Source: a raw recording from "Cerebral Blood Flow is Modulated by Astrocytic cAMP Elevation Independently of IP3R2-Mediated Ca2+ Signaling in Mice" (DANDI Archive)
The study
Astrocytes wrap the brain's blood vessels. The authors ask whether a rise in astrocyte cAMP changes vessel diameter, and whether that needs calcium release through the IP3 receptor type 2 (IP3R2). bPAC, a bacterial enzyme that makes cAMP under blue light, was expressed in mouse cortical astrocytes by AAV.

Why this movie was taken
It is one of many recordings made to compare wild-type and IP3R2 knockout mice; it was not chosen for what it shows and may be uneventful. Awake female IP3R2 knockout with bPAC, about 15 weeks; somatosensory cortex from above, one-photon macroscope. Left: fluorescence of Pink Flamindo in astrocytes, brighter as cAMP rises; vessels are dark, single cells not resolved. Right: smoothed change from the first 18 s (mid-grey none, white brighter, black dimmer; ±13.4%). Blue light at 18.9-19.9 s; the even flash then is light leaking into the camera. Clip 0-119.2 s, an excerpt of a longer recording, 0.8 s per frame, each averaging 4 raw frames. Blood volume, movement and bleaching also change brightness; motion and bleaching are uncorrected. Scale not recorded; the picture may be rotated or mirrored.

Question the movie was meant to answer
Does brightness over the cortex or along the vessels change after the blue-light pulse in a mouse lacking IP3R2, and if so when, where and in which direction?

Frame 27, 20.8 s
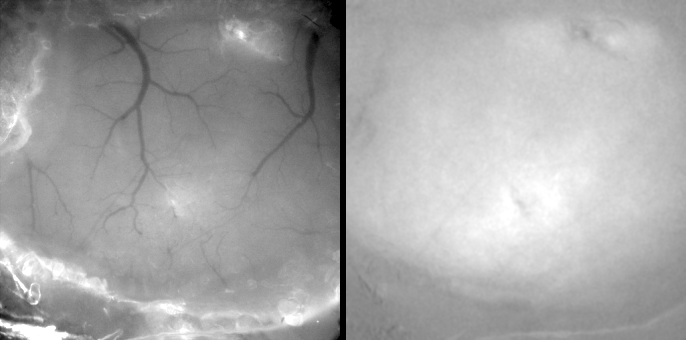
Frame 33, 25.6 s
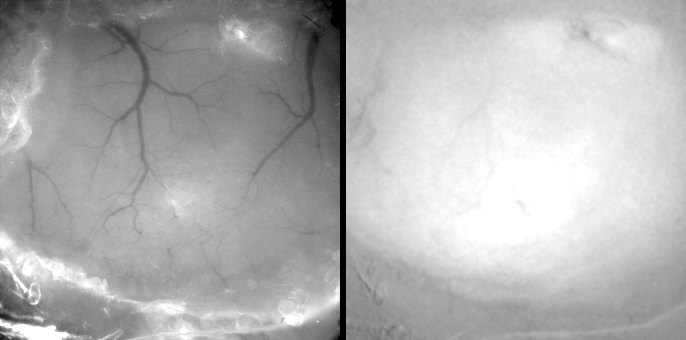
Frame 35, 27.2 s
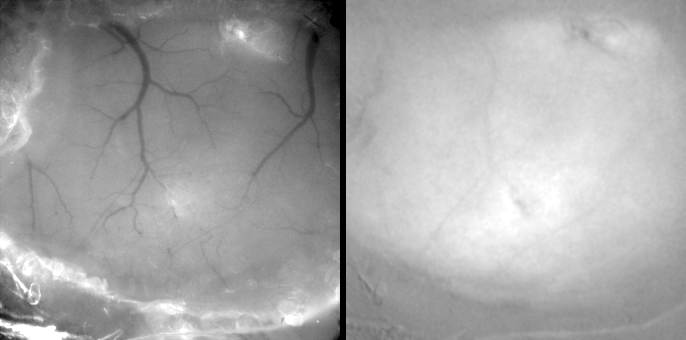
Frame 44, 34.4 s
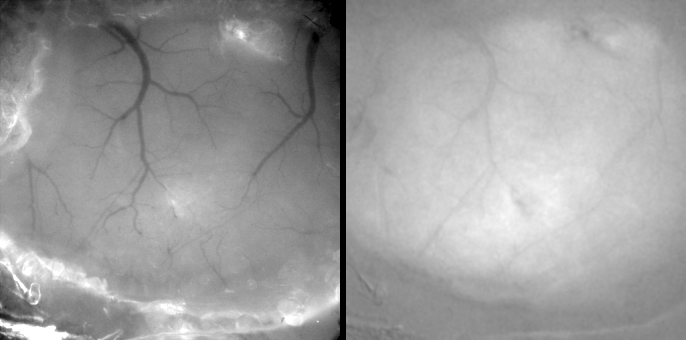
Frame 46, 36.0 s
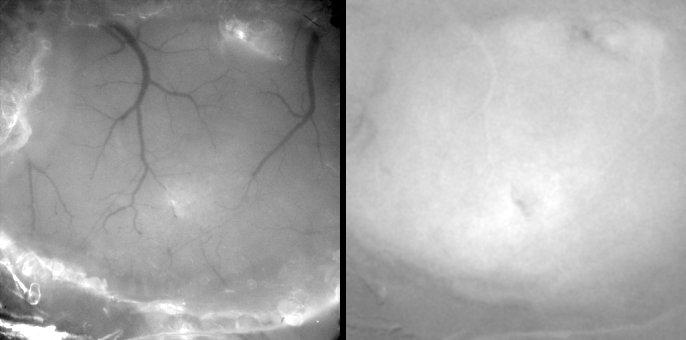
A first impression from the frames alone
A narrow slit of weak response widens into an oval of early recovery inside the strongest responding area. Seen: at 20.8-27.2 s only a small elongated dark slit lies inside the high-gain core. By 44-57 s it is a broader oval, and by 66-77 s its low signal merges with recovered cortex on the left. Inference: a fixed unresponsive background would keep a constant shape and a constant share of the gain, so an outward-spreading early fall in cAMP is possible, for example reactive astrocytes at an injection site with more phosphodiesterase or less bPAC. Alternative: the slit lies in line with a thin dark course from the trunk's fork (visible at 44.0-57.6 s), so a vessel through the spot may be filling and dimming it.

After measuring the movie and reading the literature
Early-fading pocket around a bright cortical spot
In both recordings of one mouse, a small patch around a bright spot in the brain's surface lost its light-triggered cAMP signal (a chemical messenger in support cells) a few seconds before the tissue around it, for a reason this movie cannot settle.

What the movie cannot settle comes first. There is no histology, no haemoglobin channel, no inhibitor and no light-dose series, and the source paper could not be opened. The cause below is inference. The pocket is one animal's: 2 of 2 recordings of this mouse, 0 of 4 other mice.

Blue light raised the astrocyte cAMP signal over the window. On a bright, scar-like spot there is first a thin slit of weaker gain, 10.9% against 14.4% nearby. A brighter resting background explains part of it; the absolute rise is also smaller. Around it lies a pocket about 17 px in radius that fades sooner. With each area scaled to its own gain and floor, the pocket reaches half-recovery at 55.7 s and the ring at 62.0 s; in the second recording 60.2 and 67.2 s. None of 60 random placements elsewhere in the core matches this in either recording. A fixed dull background cannot do this. The lead varies with threshold, from 2 to 8 s, and is only 2-3 s against the earliest side of the ring.

The reader's outward spread is not supported. Timing is flat inside 12 px, and the notch deepens fourfold while its half-width grows from 16 to 21 px. The late opening to the left is the left cortex fading.

Why early? Across the core, duration follows flash brightness better than amplitude does, and more light is known to lengthen this sensor's response to bPAC. But the flash is bright at the spot, and would predict recovery there at 65-71 s. Light shortage is therefore unlikely. Less bPAC in the astrocytes at this site remains the simplest reading, about 42%. Faster breakdown of cAMP in reactive astrocytes is possible; virus injection and bPAC are each associated with gliosis in other preparations. Comparing an earlier with a faster copy of the ring does not decide.

Blood volume is a stronger rival than I first stated. In the main movie the pocket's deficit and the trunk vessel's darkening share a slow course (r 0.82). In the second recording they do not (0.30), and the deficit persists when the vessel signal is gone; fast changes oppose each other in both. It is not excluded.

Bright spots do not generally recover early: the top spot here keeps time with its ring, and one in mouse 301 is late. The finding is a repeatable local oddity, most likely of expression or scarring. Its practical message is to keep such spots out of averaged response durations.

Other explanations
1) Blood volume or a local vessel, about 22%. For: a change of 1.2% would suffice; in the main movie the pocket deficit and the gain-scaled trunk-vessel darkening have similar slow courses (r 0.82; troughs 64 and 52 s, overlapping). My first report said these were more separate in time; that was wrong. Against: in 16130295 the slow correlation is 0.30 and the trunk signal is about zero or positive after 65 s while the pocket deficit is still 0.8-0.9%; fast pocket residual opposes the vessel (-0.60, -0.53); fast fluctuations in the pocket are slightly smaller than in the ring (slope 0.94-0.95); oval, not line. No haemoglobin channel, so not excluded.

2) Faster cAMP clearance (reactive astrocytes, more phosphodiesterase), about 17%. For: high early gain (14.4%) in the left shoulder yet early fall; flash dose does not explain the pocket. Against: shift fits slightly better than speed-up; nothing measures the enzyme or shows gliosis.

3) Other depth or cell mixture summed by one-photon imaging, about 12%. Scatter from the ring alone would delay, not advance, recovery; signal from deeper tissue untested.

4) Constant bright background alone: explains much of the slit, cancels in normalised timing; under 4%.

5) Motion, focus, display: motion at most 0.15 px (0.7 px in 16130295); slow focus change untested; under 3%.

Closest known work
Nearest: PMC5544736 (passages opened): Pink Flamindo with bPAC in HeLa cells; amplitude and duration depend on light duration. Same sensor and enzyme. Left as new here: a fixed pocket of short duration at a bright spot in living cortex, not predicted by flash brightness, in one mouse.

PMC8522238 (passages opened): longer light gives larger and longer cAMP-gated currents with a bPAC variant in neurons; bPAC has dark activity. No tissue map.

PMC8760681 (passages opened): bPAC in hippocampal neurons with astrogliosis independent of light; mCherry controls also had astrogliosis, possibly implant scarring. Neurons, no cAMP kinetics.

PMC10944330 (passages opened): gliosis near AAV8 injections, related to expression; saline only very locally. No cAMP imaging.

PMC6981284 (passages opened): Pink Flamindo in cortical astrocytes with noradrenaline; no bPAC.

PMC3479098, PMC10487464 (abstracts only): blood flow and astrocyte calcium. Searches on phosphodiesterase in reactive astrocytes gave no cortical map of cAMP recovery.

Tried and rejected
Motion: at most 0.15 px. Saturated pixels: none. Constant background: cancels. Chance dip: 0 of 60 random placements in either recording as deep. Outward front: not supported. Local light shortage: predicted later, not earlier, recovery. General property of mice: absent in 4 of 4 others. Rule for bright spots: no. This mouse's top spot has weak gain but the same timing as its ring (45.6 vs 45.7 s; 50.1 vs 49.9 s), and a spot in mouse 301 recovers later than its ring (60.8 vs 57.6 s). Shift versus speed-up: undecided.

Could processing produce it? Averaging 4 raw frames (0.8 s) and resizing cannot make a lead of several seconds in one fixed place; 8-bit steps average out over areas. The right panel's smoothing and fixed scale were avoided by using the left panel. The excerpt ends at 119 s with brightness still falling (pocket -1.8, ring -2.6 %/min; -0.6 and -1.1 in 16130295), so the floor is uncertain; floor choice changes the size (about 3.5 to 7 s) but not the sign. One-photon imaging sums depths, which could mix cell layers.

